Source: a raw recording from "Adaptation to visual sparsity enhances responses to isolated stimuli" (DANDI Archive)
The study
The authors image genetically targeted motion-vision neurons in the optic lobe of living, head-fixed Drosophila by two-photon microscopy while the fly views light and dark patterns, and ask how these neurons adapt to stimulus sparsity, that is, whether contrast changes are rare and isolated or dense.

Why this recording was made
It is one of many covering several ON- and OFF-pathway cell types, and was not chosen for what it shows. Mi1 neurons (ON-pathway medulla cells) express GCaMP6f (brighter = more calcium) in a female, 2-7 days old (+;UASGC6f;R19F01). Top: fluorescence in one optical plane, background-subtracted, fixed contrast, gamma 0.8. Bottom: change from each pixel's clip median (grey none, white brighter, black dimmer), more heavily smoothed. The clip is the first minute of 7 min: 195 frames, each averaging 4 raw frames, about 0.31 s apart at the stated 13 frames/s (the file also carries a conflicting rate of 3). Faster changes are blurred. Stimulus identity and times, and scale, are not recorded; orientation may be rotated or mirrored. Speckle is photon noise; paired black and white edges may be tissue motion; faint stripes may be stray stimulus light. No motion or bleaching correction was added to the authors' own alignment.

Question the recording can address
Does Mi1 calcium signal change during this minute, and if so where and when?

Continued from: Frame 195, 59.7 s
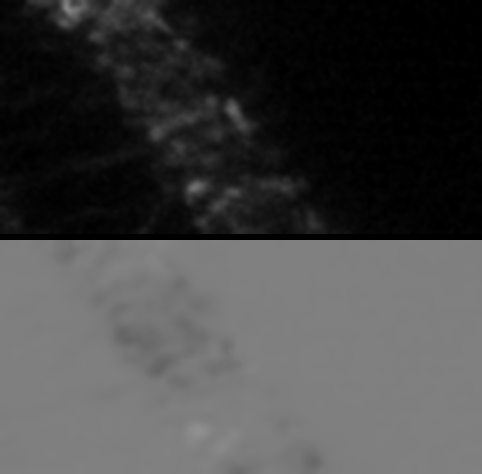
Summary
Mi1 neurons carry the ON signal through medulla columns. From other work, light reduces L1's glutamatergic inhibition, with GABA receptors also shaping the ON response (PMC6845231); Mi1 depolarises, calcium enters, and acetylcholine reaches T4 (PMC5435463). GCaMP6f reports the calcium step here, in a band of arbors and the neurites entering it. The population peaked at 0.3 s, before any screen light is detectable, so scan onset may be the trigger. It rose everywhere at once at 4.3 s, just after stray screen light first appears at 4.0 s. Nine band-wide waves then crossed the map in about 0.6–0.9 s each, peaking near 7.4, 13.5, 20.0, 25.8, 32.0, 37.5, 44.3, 50.2 and 56.3 s. Intervals were about 5.5–7 s and direction alternated, starting from the bright-varicosity end at 7.1 s; the first wave's order is the least certain. Between waves small groups of columns responded separately, for example at 28.6, 40.0, 47.1 and 53.2 s. From 8.9 to 16 s the band stayed raised, on average about 1.7 times its median; after later waves it fell to or below median within about a second.

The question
The movie answers this clearly: Mi1 calcium changes repeatedly throughout the minute, along the entire band and in several entering neurites, sometimes in a wave and sometimes in only a few columns. The best evidence is the simultaneous rise at 4.3 s, the waves at 25.2–26.2, 31.7–32.3, 37.2–37.8 and 56.0–56.6 s, the local responses at 28.6 and 47.1 s, and the quiet frames at 3.4, 21.8 and 52.0 s. The rises reverse, recur and keep the arbors' shapes, so neither bleaching nor movement explains them; tissue shifts are no larger before waves than at other times. In another fly's Mi1 recording from the same dataset, band-wide peaks fall within about 0.3 s of these from 4.3 s onward, mostly with the same alternation, so the waves are almost certainly locked to the stimulus. Movement does make 18.2 s, parts of 31.7 s and the very bright end varicosities unreliable. The stimulus behind each response cannot be identified. Wave peaks of 2.4–3.4 times median show no steady decline, but adaptation to sparsity cannot be judged.

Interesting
1. Waves crossed the columns in alternating directions about every six seconds. A bright edge or bar sweeping back and forth would do this. Confidence is high that the alternation is real and stimulus-locked, as two other Mi1 recordings also show it, and moderate for the type of stimulus, with only two to four frames per wave. Mapping receptive fields, then presenting edges in both directions with faster imaging and stimulus timing, would test it.

2. Calcium stayed raised from about 8 to 16 s and then settled, and the other fly did much the same. Denser drive early in the sequence, or slow adaptation to a new light level, could explain it. Confidence is moderate that it is stimulus-linked and low for the cause. Aligning the trace to the recorded stimulus, and repeating that stretch later in the recording, would separate these.

3. In the cluster active from 58.5 s, the far-edge part faded before the entry-side swelling, still raised at 59.7 s. These may be different cells, or one axon may clear calcium differently along its depth. Confidence is low. Sparse labelling of single Mi1 cells, imaged across layers, would separate these.

